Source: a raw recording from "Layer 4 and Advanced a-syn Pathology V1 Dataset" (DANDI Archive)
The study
Alpha-synuclein preformed fibrils, which seed Lewy-like aggregates, were injected into mouse primary visual cortex (V1). Neuronal calcium was later imaged there in vivo, in layer 4 (3-6 months) and at an advanced stage (11-13 months).

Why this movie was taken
It is one of many recordings made to follow V1 activity, not chosen for what it shows. A live Thy1-jRGECO1a mouse was imaged by two-photon 12 months after injection; the file does not say whether it received fibrils or was a control. The run is labelled DG, read as drifting gratings; stimulus times are not stored. jRGECO1a, a red calcium indicator in excitatory neurons, brightens when they fire; it does not label aggregates. Left: fluorescence. Right: same field, rise above each pixel's 30th percentile in this clip, black 0% to white +30%; fine speckle is noise, embossed edges are tissue motion. The clip is 59.6 s cut from a longer run: 10 raw frames/s, 4 averaged per frame (0.4 s), rigidly aligned and smoothed in time and space, so brief events are blurred. Bleaching is not corrected. Scale not recorded; the picture may be rotated or mirrored.

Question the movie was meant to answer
Which parts of the field, if any, change in calcium signal during the run, when, and are changes shared or separate?

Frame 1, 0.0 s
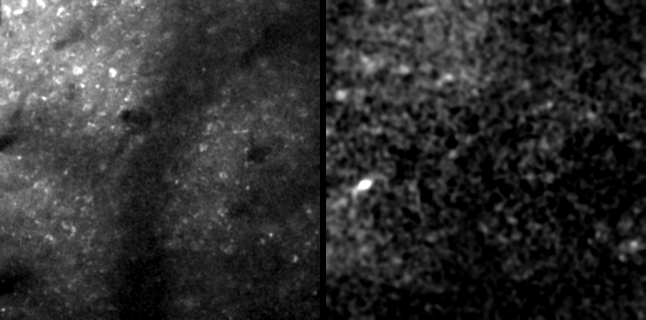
Excitatory neurons of primary visual cortex are being filmed in a living mouse, 12 months after injection. Their cell bodies sit in a mesh of dendrites and axons, the neuropil, threaded by blood vessels. When such a neuron fires, calcium enters through voltage-gated channels and jRGECO1a brightens, then fades as calcium is cleared; in other Thy1-jRGECO1a mice the signal halves within about 0.1 to 0.2 s of a response ending [PMC6181368]. In healthy V1, drifting gratings drive neurons according to their preferred orientation and direction, so different subsets should respond to different stimuli. Whether synuclein pathology alters this cannot be judged from one animal of unknown treatment.

At the start, activity is sparse. One compact, slightly elongated source is near the top of the +30% scale, probably a single soma or a thick process, while its surroundings stay low. A few weaker spots are raised in the brightest tissue, and a small group across the broad dark band is modestly elevated. That band is probably the shadow of an overlying vessel, and the smaller dark gaps are probably vessels too, so low signal there does not mean silent neurons. The many bright grains at rest could be cells, processes or indicator accumulated in lysosomes, which these mouse lines show [PMC6181368]; brightness alone does not mean firing. A diffuse elevation of about 5 to 6% in the neuropil on the near side of the band is probably shared activity.

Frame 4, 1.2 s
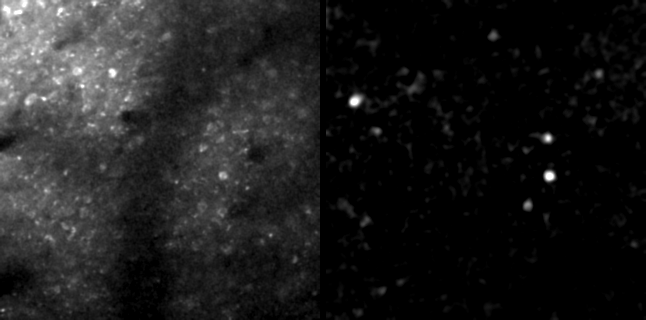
Different neurons take turns being active, rather than the whole field rising together. The elongated source that was bright at the start fades strongly by 0.4 s and is nearly gone by 0.8 s, as expected when firing stops and calcium is cleared. By 0.4 s a round soma across the dark band has lit up, and it stays high through 1.2 s, which suggests continued spiking, although the temporal smoothing also stretches it. By 0.8 s a second soma in the brightest tissue and a smaller source near the first soma have joined, with weaker neighbours. This staggered, overlapping recruitment could reflect stimulus tuning or ongoing activity; without stimulus times the two cannot be separated.

The diffuse neuropil elevation disappears within about a second, which fits falling shared input. The tissue also slides sideways by a small fraction of a cell width in that second, so motion may contribute a little.

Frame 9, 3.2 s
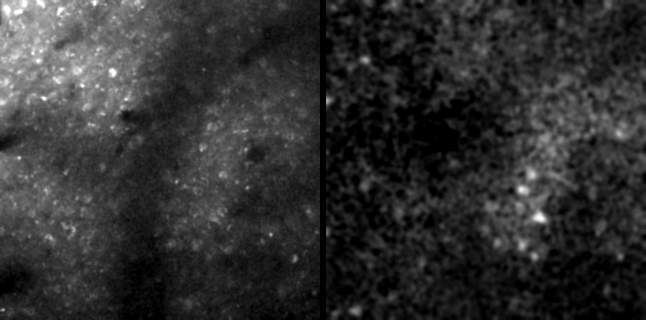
The network switches from a few isolated neurons to a shared, regional rise in calcium. The somata active at 1.2 s fade sharply by 1.6 s and are lost in background by 2.0 s, consistent with firing having stopped and calcium being cleared. From 2.4 s a faint elevation spreads through much of the neuropil. By 3.2 s it is strongest in the tissue across the dark band, about 6 to 8% against 2 to 3% on the near side, and a cluster of compact sources there, probably somata or thick processes, has brightened within about a second. These lie at different places from the earlier active somata, so a different local subset is being recruited.

Neuropil rising with nearby cells suggests common input reaching many dendrites and axons, either visual drive or a spontaneous population event. In other mice, V1 neuropil responds to moving gratings more reliably than the neighbouring somata do [PMC5519560], so visual drive is plausible. The resting pattern of cells and vessels stays matched through the rise, so a focus shift is unlikely to have produced it.

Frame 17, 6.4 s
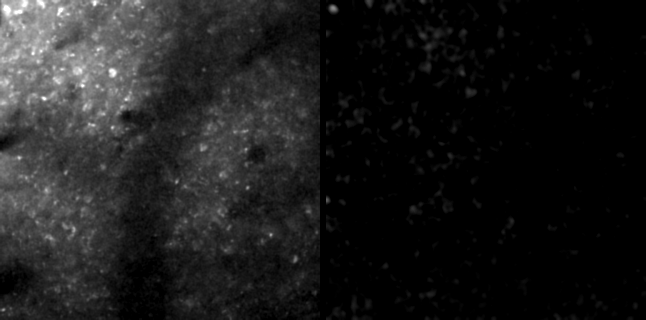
The regional event breaks up, and firing returns to scattered single neurons. Most of the compact sources in the cluster weaken by 3.6 s, while one stays bright and is gone by 4.4 s, so cells recruited together do not stop together. The surrounding neuropil fades more gradually and is still faintly raised at 4.8 s, perhaps because continuing input or weak activity in many processes outlasts the strongest cells. One source farther out builds from 4.4 to 5.2 s, when two others, well separated, also stand out: the round soma that fired at 1.2 s and a compact cell near the far edge. All three fade by 6.0 s, which suggests brief, separate bursts, while the neuropil makes a weak rise of about 2% around 5.6 s.

At 6.4 s fluorescence drops by about 4% within one frame, and nearly the whole field reaches or passes below its baseline. That baseline is only the quieter level of this clip, not true silence. The cells and vessels look the same before and after, and this indicator decays fast enough for such a drop, so a pause in activity across many neurons is the likelier reading. The sharply bounded low patch at 4.4 to 4.8 s remains unexplained.

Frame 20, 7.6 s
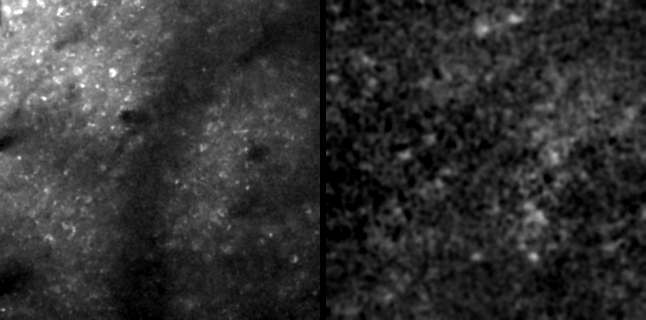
The network enters a second broad calcium rise, again strongest in the tissue across the dark band, where the event at 3.2 s was also centred. Almost no neuron or neuropil patch rises above its baseline at 6.8 s, the lowest point so far. By 7.2 s a faint elevation has spread through the neuropil, and by 7.6 s it is clearly stronger, about 6 to 8% across the band and 3% on the near side. A small cluster of compact sources across the band is already emerging at 7.2 s and brightens with its surroundings. A pair in the dimmer tissue farther along and a few scattered sources also stand out by 7.6 s, so some cells or processes rise well above the shared background.

Recurrence in the same region suggests input that repeatedly reaches this local population, whether visual or spontaneous; two events do not establish a rhythm. The uneven spread, with the region across the band gaining about twice as much as the near side, fits neural input better than a change affecting the whole picture.

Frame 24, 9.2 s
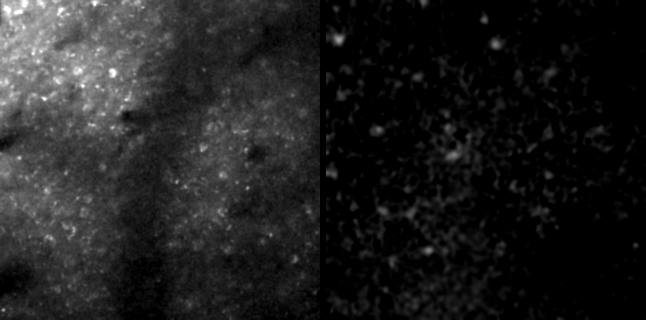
The shared event peaks at about 8.0 s and then gives way to scattered, separate activity. At the peak, the neuropil across the dark band is most raised and several compact sources stand out from it. The pair in the dimmer tissue also peaks then and is lost by 8.8 s, so these cells or processes follow the regional rise closely, as common input would predict.

Other sources keep their own timing. One on the near side of the band builds from 8.0 s, peaks at 8.4 s and is gone by 9.2 s. By 8.8 s a new set appears, including one at the band's edge, one in the brightest tissue and one near the former pair but at a different position. These persist at 9.2 s, when their surroundings are low, so they are probably firing independently.

The neuropil's fall fits declining input and calcium clearance. Tissue far across the band drops first and the near side last, so the shared input probably ends at different times in different regions.

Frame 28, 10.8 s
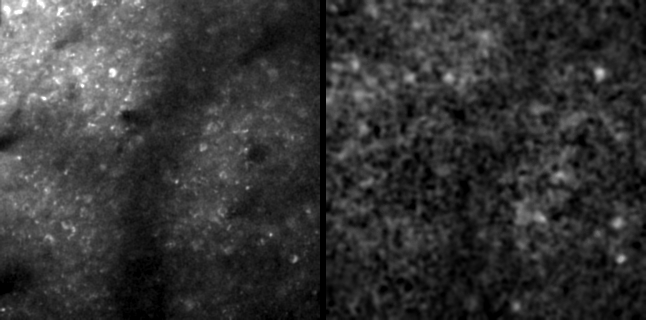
The network goes from near quiet to a third shared calcium rise, broader than the first two. The scattered sources of 9.2 s mostly fade by 9.6 s; one near the band outlasts them and is lost by 10.0 s, consistent with separate bursts ending. A diffuse elevation then spreads through the neuropil at 10.4 s and strengthens by 10.8 s, to about 5 to 7% on both sides of the band, including the brightest tissue.

Individual neurons join at different times. A compact source far across the band is faint at 10.0 s and bright by 10.4 s, ahead of most others. A ring-shaped soma farther along, near the far edge, its dim centre probably the nucleus, follows at 10.4 s and brightens further; it also fired at 5.2 s, outside the shared rises. By 10.8 s a local cluster, another source near that soma and a few in the brightest tissue stand out.

Common input could explain this wider recruitment. The three rises, at 3.2, about 8 and 10.8 s, are a few seconds apart, as a repeated stimulus could produce, but three events are too few to show a rhythm.

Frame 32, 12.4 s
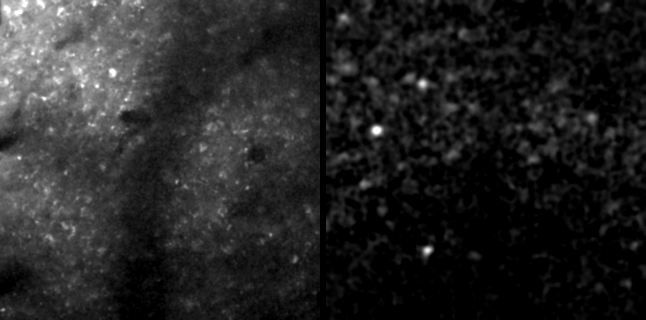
The third shared rise ends, and separate bursts now dominate, mostly in the brightest tissue. The diffuse elevation holds through 11.2 s and then falls, while cells across the dark band drop out one by one. The leading compact source and the ring-shaped soma are lost by 11.2 s, and the local cluster fades by 11.6 s, as expected when shared drive wanes and calcium is cleared.

Other neurons do not follow this decline. A source in the brightest tissue near the band, weak at 10.8 s, reaches the top of the scale at 11.2 s, stays high at 11.6 s and has largely faded by 12.0 s. A neighbour builds at 12.0 s, and by 12.4 s two more, well apart, have brightened sharply. Their rise against falling surroundings suggests separate firing, from tuning or ongoing activity.

Half the field falls to its baseline by 12.0 s while the neuropil of the brightest tissue stays weakly raised, so the shared input ends region by region.

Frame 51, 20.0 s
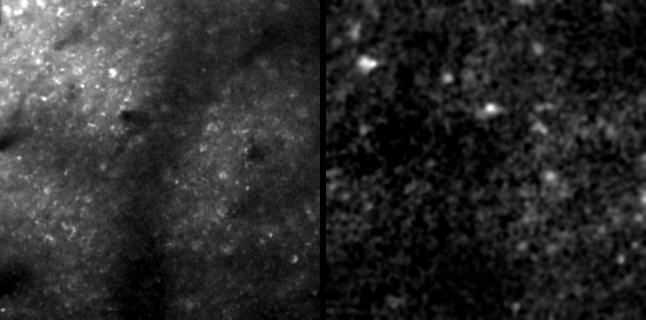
The network passes through a quiet stretch with separate bursts, then makes two shared calcium rises in quick succession. The three sources active at 12.4 s have faded by about 14 s, and at 14.8 s almost the whole field sits at or below baseline. By 16.0 s a different set is active: two sources in the brightest tissue, two far across the band and one at its edge. The neuropil then rises together from 16.4 s and peaks at 16.8 s with about 90% of the field raised. It is gone across the band by 17.6 s but lingers on the near side. A second rise starts locally far across the band at 18.8 s, peaks at 19.2 s at about 9% there and 2 to 3% on the near side, and is waning by 20.0 s, when a soma within it brightens.

The ring-shaped soma near the far edge, also bright at rest, fires in separate bursts that peak near 15.2, 17.2 and 19.2 s. The last two fall within shared rises, but the first is nearly alone, so it has drive of its own or a lower threshold.

The rises near 3.2, 8, 11 and 19.2 s are spaced by roughly 4 s or a multiple of it, with the 16.8 s rise out of step. A repeating visual drive with extra events on top is therefore possible. Meanwhile separate sources, one within the band's shadow, show that shading does not mean silence.

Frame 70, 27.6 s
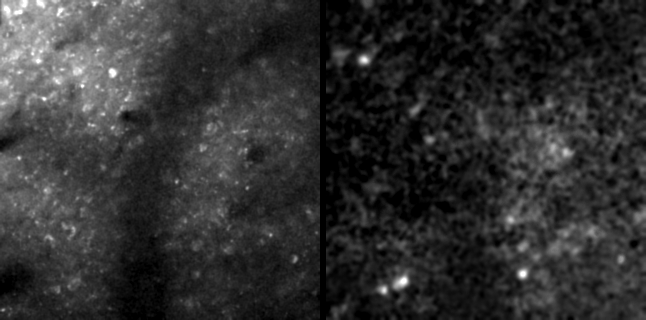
The network goes through two more shared calcium rises, separated by near quiet, with a mix of recurring and new cells standing out. The rise that peaked at 19.2 s is gone by 21.2 s, when nearly the whole field sits at or below baseline. From 22.4 s calcium builds slowly, and by 24.0 s it is raised over about four-fifths of the field. Several compact sources stand out across the dark band, and a soma in the shaded tissue reaches the top of the scale from 23.2 s, then has largely faded by 25.2 s. At 27.6 s the rise is again concentrated across the band, about 6 to 9% there against 2 to 3% on the near side.

Two cells across the band, the ring-shaped soma near the far edge and a compact source, join both rises, peaking near 23 s and again near 27 s. Other sources differ between them, so common input probably reaches a stable core plus changing partners.

Individual timing persists. A soma in the brightest tissue is raised at 25.2 s and still at 26.4 s, when the field is otherwise almost dark, then is lost by 27.6 s. This suggests firing independent of the shared events. A source on the near side recurs from 22.4 s, with a brighter neighbour at 27.6 s.

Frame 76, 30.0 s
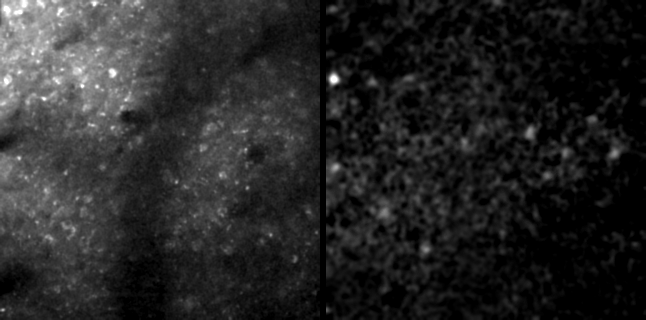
The network passes from one shared calcium rise into another that spreads more evenly. The event across the dark band fades by 28.0 to 28.4 s, along with the bright neighbouring sources on the near side. The neuropil then rises from 28.8 s, peaks around 29.2 s with nearly the whole field raised, and recedes by 30.0 s. This time the near side, including the brightest tissue, gains about 7%, almost as much as the 7 to 9% across the band, so shared input is not tied to the region across the band. It also comes only about 2 s after the previous peak.

Individual sources are staggered around this rise. An adjacent pair in the brightest tissue starts at 28.4 s, ahead of the neuropil; one member leads, the other dominates by 29.2 s, and both are nearly gone by 30.0 s. They could be two cells or parts of one. Two sources across the band peak at 29.2 to 29.6 s, while another at the field's edge reaches the top of the scale at 30.0 s, as the neuropil falls. Common input therefore seems to overlap with separate firing.

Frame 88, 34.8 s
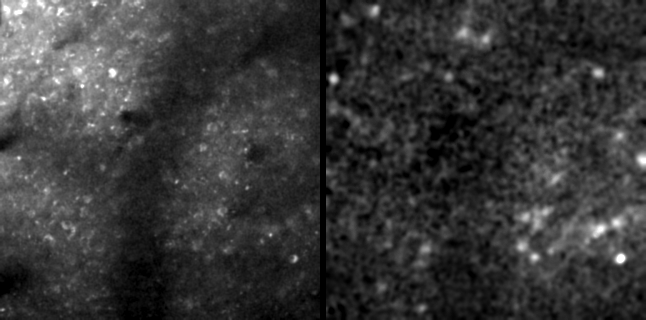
The network produces two more shared calcium rises across the dark band, with individually timed firing between them. Nearly the whole field is at or below baseline at 30.8 s. By 31.6 s the region across the band is raised; this fades by 32.4 s, returns locally at 34.0 s and is broad and strong by 34.8 s, at about 7 to 11% across the band, with a cluster and a line of compact or elongated sources, probably somata and processes.

A ring-shaped soma near the far edge reaches the top of the scale in both rises and is only weak between them. Its bursts near 22.8, 26.8, 31.6 and 34.8 s come about every 4 s. Such spacing would fit a repeated visual stimulus, though stimulus times are not stored.

Other neurons do the opposite. A soma in the brightest tissue builds at 32.4 s, peaks at 33.2 s and is lost by 34.0 s, while a source across the band stays active through the same lull. Their rise in a nearly dark field fits tuning or ongoing activity.

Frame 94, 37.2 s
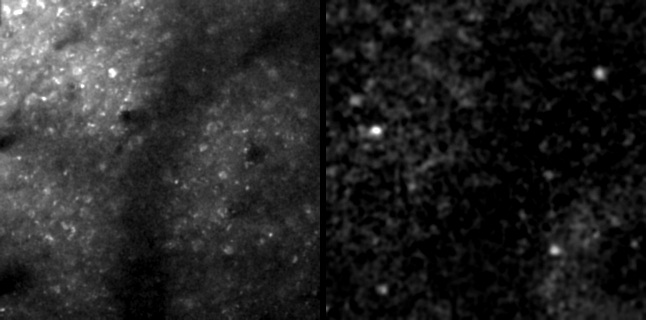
The shared rise across the dark band collapses, and a slightly smaller one follows with a different distribution and different leading cells. The cluster and line of sources mostly fade by 35.6 s. The ring-shaped soma dims over the same period and is lost by 36.0 s, together with the regional event.

From 36.0 to 36.8 s a diffuse elevation covers the near side and much of the tissue across the band, about 4 to 7%, with one confined patch of neuropil across the band standing out. At that patch's edge a soma, barely visible at rest, brightens at 36.4 s and peaks at 36.8 s. The patch could be local axons and dendrites sharing its input, or partly its own processes.

In the brightest tissue, firing passes between cells: one source peaks at 35.6 to 36.0 s, as the field quiets, and another takes over by 36.4 s. By 37.2 s this second source and the soma outlast most of the neuropil elevation, so separate firing probably continues while shared input wanes first across the band.

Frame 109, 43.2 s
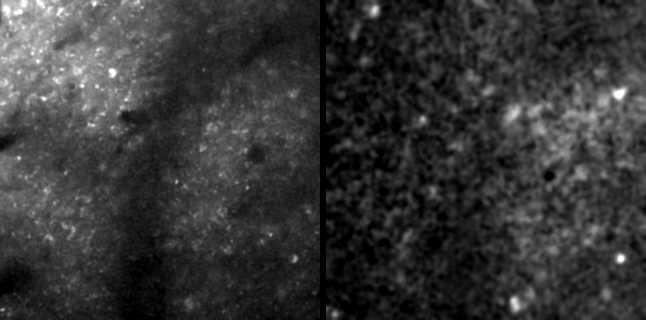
The network passes through two more shared calcium rises across the dark band, and their centre shifts. At 38.4 s only one neuropil patch there stays raised in an otherwise dark field. By 39.2 s the elevation has spread around it with a cluster of compact sources, then it weakens through 41.2 s. After near quiet at 42.4 s, a stronger, wider rise appears by 43.2 s, about 10 to 11% across the band against 2 to 3% on the near side, and now strongest in a different part of that tissue, so shared input probably reaches changing local populations.

The ring-shaped soma near the far edge brightens at 38.8 to 39.2 s and is nearly lost by 40.0 s, while neuropil stays raised. It is bright again at 42.4 s, just before the next rise. Its bursts still come about every 4 s, so it may answer the same recurring drive early and briefly.

At 43.2 s a cell that is bright at rest stays near its own baseline and stands out as a dark spot in the risen neuropil. It is not joining this event, which shows that the common input does not recruit every cell.

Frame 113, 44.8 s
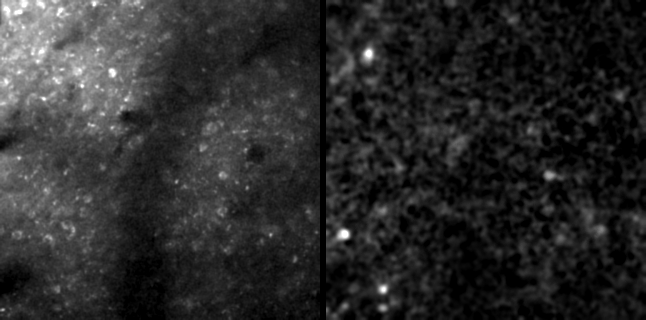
The shared calcium rise across the dark band ends within about a second, and separate firing takes over, largely on the near side. The neuropil is still raised at 43.6 s, weaker at 44.0 s and much reduced by 44.4 s. The ring-shaped soma is already weak at 43.6 s and lost by 44.0 s, so it led this rise and stopped first, again keeping its own timing. Two neighbouring somata or thick processes far across the band are staggered: one is bright from 43.2 s, the other joins at 43.6 s and peaks at 44.0 s. Both outlast most of the neuropil, then fade.

By 44.8 s a source in the brightest tissue, a ring-shaped soma near the near edge and another source farther along have brightened sharply, as tuning or ongoing activity could produce, while the near-side neuropil begins to rise around them.

The bright-at-rest cell that stayed out of the shared rise climbs from 44.0 s and is about 20% above its baseline from 44.4 s, with a faint process beside it. It therefore probably starts firing as its neighbours stop.

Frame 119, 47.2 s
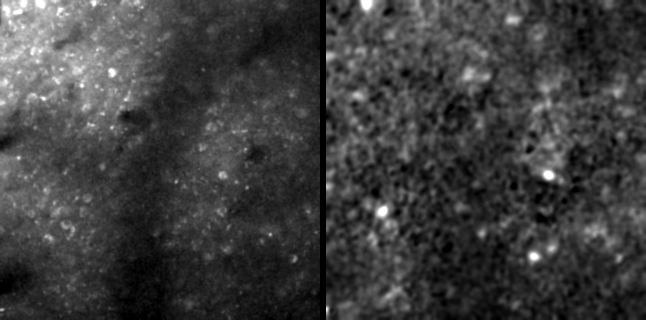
Separate firing gives way first to a shared calcium rise on the near side, then to the largest rise so far, with one cell across the dark band peaking late. The source in the brightest tissue and the ring-shaped soma near the near edge are lost by 45.6 s. Around 45.2 to 45.6 s the near-side neuropil is raised by about 6% while tissue across the band stays near 2%; this wanes by 46.4 s. It is the reverse of the usual bias and shows that the two sides can receive input at different times. By 46.8 s calcium is raised across nearly the whole field, reaching about 8 to 9% on both sides at 47.2 s. A close pair of compact sources across the band brightens with it, as common input could produce.

One near-side source fires at 45.2 s, fades, and returns with this rise, so a neuron can be active both alone and within a shared event. The cell that began firing at 44.0 s stays raised to 45.6 s, weakens by 46.4 s and reaches the top of the scale at 47.2 s, after the patch beside it. The tissue also slips sideways slightly at 47.2 s, which may darken or brighten the edges of neighbouring cells.

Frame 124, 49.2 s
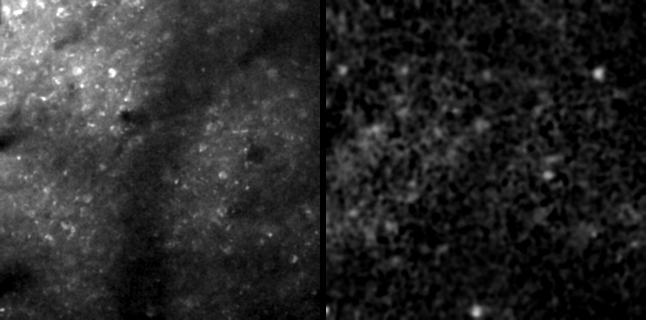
The shared calcium rise falls by about half in 0.8 s, holds at a lower level until 48.8 s and then wanes, while neurons go back to firing in turn. The close pair of compact sources across the dark band is largely gone by 48.0 s. The cell bright at 47.2 s holds through 47.6 s, dims sharply by 48.0 s but stays raised to 49.2 s. Its indicator should decay within a fraction of a second, so low-level firing probably keeps it up.

Other neurons peak as the neuropil falls. One near the far edge is strongest at 47.6 to 48.0 s and fades by 48.8 s. Three sources in the brightest tissue are most raised at 48.8 s, beside a faint neuropil patch, probably a weak local input. Another at the field's edge appears at 48.4 s and persists, while a separate soma far across the band brightens sharply only at 49.2 s.

These staggered local rises against a falling background fit separate firing better than any shared cause.

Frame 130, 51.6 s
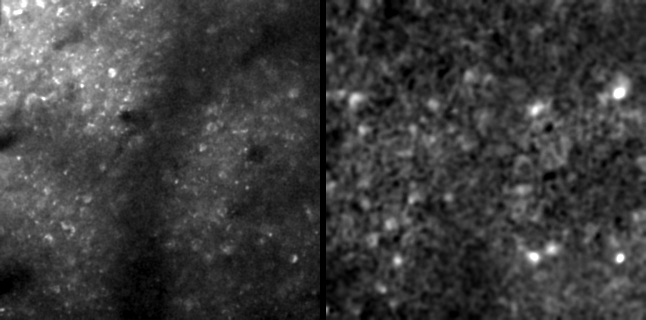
The network falls into a regional lull across the dark band, then enters another shared calcium rise that reaches most of the field. The separate soma that brightened at 49.2 s fades through 50.0 s and is lost by 50.4 s, as expected once firing stops and calcium is cleared. Tissue across the band sits at or below baseline from 50.0 to 50.8 s, while near-side neuropil stays raised by about 3%.

The ring-shaped soma near the far edge is already emerging at 50.8 s and reaches the top of the scale by 51.2 s. Neuropil and a staggered set of sources then join: a close pair beside a faint curved line, possibly a dendrite, and two farther along that peak at 51.6 s. By then the rise is about 9 to 11% across the band and 6 to 7% on the near side. Common input arriving while this leading cell already fires would fit; the same cell also led the rise at 43.2 s.

The cell bright at rest that led late at 47.2 s stays near its baseline and appears dark against the raised neuropil, so it is again left out of a shared event that recruits its neighbours.

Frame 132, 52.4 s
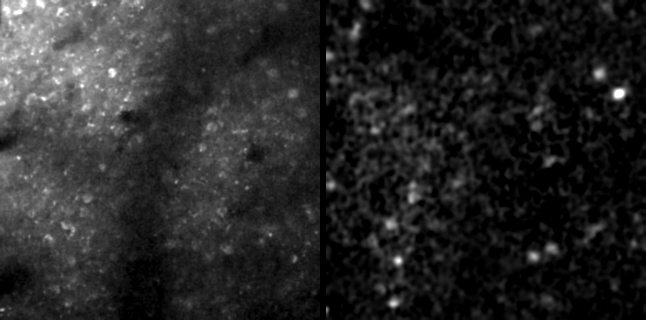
The shared calcium rise collapses across the dark band within about 0.8 s, while a few neurons keep their own timing. Neuropil there is already weaker at 52.0 s and close to baseline by 52.4 s. On the near side it stays faintly raised, so the waning input is partly regional. The fall is fast, but this indicator decays fast enough to follow it.

Cells drop out in sequence. The ring-shaped soma near the far edge, which led the rise, fades sharply by 52.0 s and is then lost, whereas the close pair holds through 52.0 s before dimming together, as shared input or two parts of one cell could produce. In the dimmer tissue, a round soma stays near the top of the scale throughout, probably from continued spiking, and a neighbouring soma brightens only at 52.4 s. These are the same two neighbours that fired in sequence around 43.6 s. A near-side source also appears at 52.0 s and persists.

New somata brightening against the fall show that separate firing continues as the shared drive ends.

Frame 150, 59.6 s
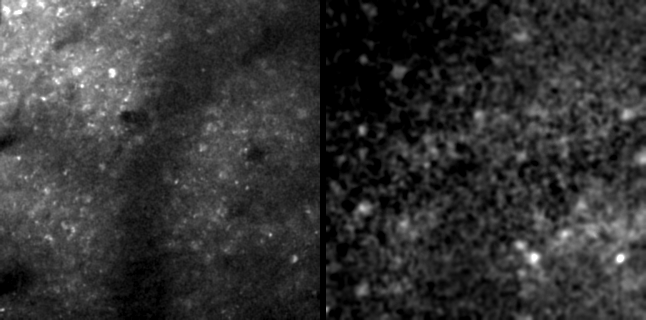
The network alternates between near quiet, separate firing and weak shared rises, then ends with a strong shared calcium rise across the dark band. Two deep lulls, at 52.8 to 53.6 s and 57.6 to 58.8 s, bracket modest rises near 54.8 and 56.4 s. By 53.6 s the round soma in the dimmer tissue is lost, but its late neighbour persists, as separate spiking would produce. The cell that is bright at rest is far above baseline at 56.0 and 57.2 s, even as its surroundings darken, which fits separate, probably sustained or repeated spiking.

The ring-shaped soma near the far edge stands out at 54.8 s, peaks again at 57.2 s, is lost in the dark field of 58.4 s and returns at 59.6 s. It is thus active both alone and within the final rise, which reaches about 8 to 12% across the band while the brightest tissue stays at baseline. One member of the close pair also returns then, beside a different partner, so its earlier partner was probably a separate cell.

Over the whole clip, the rises across the band and about a fifth of the brightest compact sources keep to a 4.0 s cycle, and the ring-shaped soma has a burst in nearly every one. Such a fixed period is probably the stimulus cycle, though the stimulus record is missing. Overall, calcium changes are both shared and separate; any link to synuclein remains untested.

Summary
Excitatory neurons of V1 take in calcium when they spike, and jRGECO1a reports this in somata and in the surrounding neuropil of dendrites and axons. Over 59.6 s this network alternated between near quiet, separate bursts and shared rises.

Single cells dominated at first (0.0 to 1.2 s). Neuropil and clustered compact sources then rose together around 3.2, 8.0, 10.8, 16.8, 19.2, 24.0, 27.6, 29.2, 31.6, 34.8, 36.4, 39.6, 43.2, 47.2, 51.6 and 59.6 s, with weaker rises between. Most were strongest across the dark band, probably a vessel's shadow, at up to about 12%. Those at 29.2 and 47.2 s were nearly even across the field, and one at 45.2 s was confined mainly to the near side, so shared input is not tied to one region.

The rises were not random in time. Tissue across the band followed a 4.0 s cycle, with about 3% amplitude against 1% on the near side. Of the 80 brightest compact sources, 15 kept to that cycle and at most one to cycles of 3.6 to 4.4 s. Events such as those at 16.8, 29.2 and 45.2 s came out of step. Between rises, neurons fired in turn, as at 9.2, 12.4, 33.2 and 44.8 s. The pattern of cells and vessels stayed matched through rises and falls, so refocusing is not needed to explain them; small sideways slips near 0 and 47 to 48 s are the main motion.

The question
The movie answers this in large part. Calcium changes were both shared and separate. Separate firing is clearest where compact sources brighten in quiet surroundings: one soma or thick process at 0.0 s, scattered sources at 9.2 s, one at the field's edge at 30.0 s and one across the band at 57.2 s. Shared rises join neuropil and several sources, mainly across the dark band, as at 34.8 and 59.6 s. Their 4.0 s period is probably the grating cycle. A second gratings run from this mouse in the same month shows the same period in its cells, while a spontaneous run from another mouse does not; a gratings run from this mouse a month later does not either, so the response is not constant. The signal scales with tissue brightness, which argues against stray light from the screen. Without stimulus times the preferred gratings cannot be read, and without treatment labels the movie cannot show whether synuclein altered any of this.

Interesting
1. One ring-shaped soma near the far edge had a burst in nearly every 4 s cycle, often starting just before the neuropil rise and ending first. It may respond broadly to every stimulus rather than to one direction. Confidence is moderate for the timing, low for the cause; stimulus logs and a tuning curve would show.

2. Sources locked to the 4 s cycle fell mostly into two groups: one peaked with the shared rise across the band, the other about 1 to 1.5 s later, including cells on the near side and one next to the ring-shaped soma. They might answer different parts of the stimulus, such as its onset and end, or be released when the first group stops. Confidence is low to moderate; averaging over logged stimulus onsets and offsets would separate these.

3. Neuropil rises sometimes stayed local, as in the patch around a soma at 36.4 to 36.8 s and the one at 38.4 s. In other mice, V1 neuropil fluctuations are coherent over at least 200 micrometres [PMC5519560], so small patches would be unusual; the scale here is unknown. They could reflect local axonal input or one cell's own dendrites. Confidence is low; sparse labelling, or separate indicators in axons and dendrites, would distinguish them.

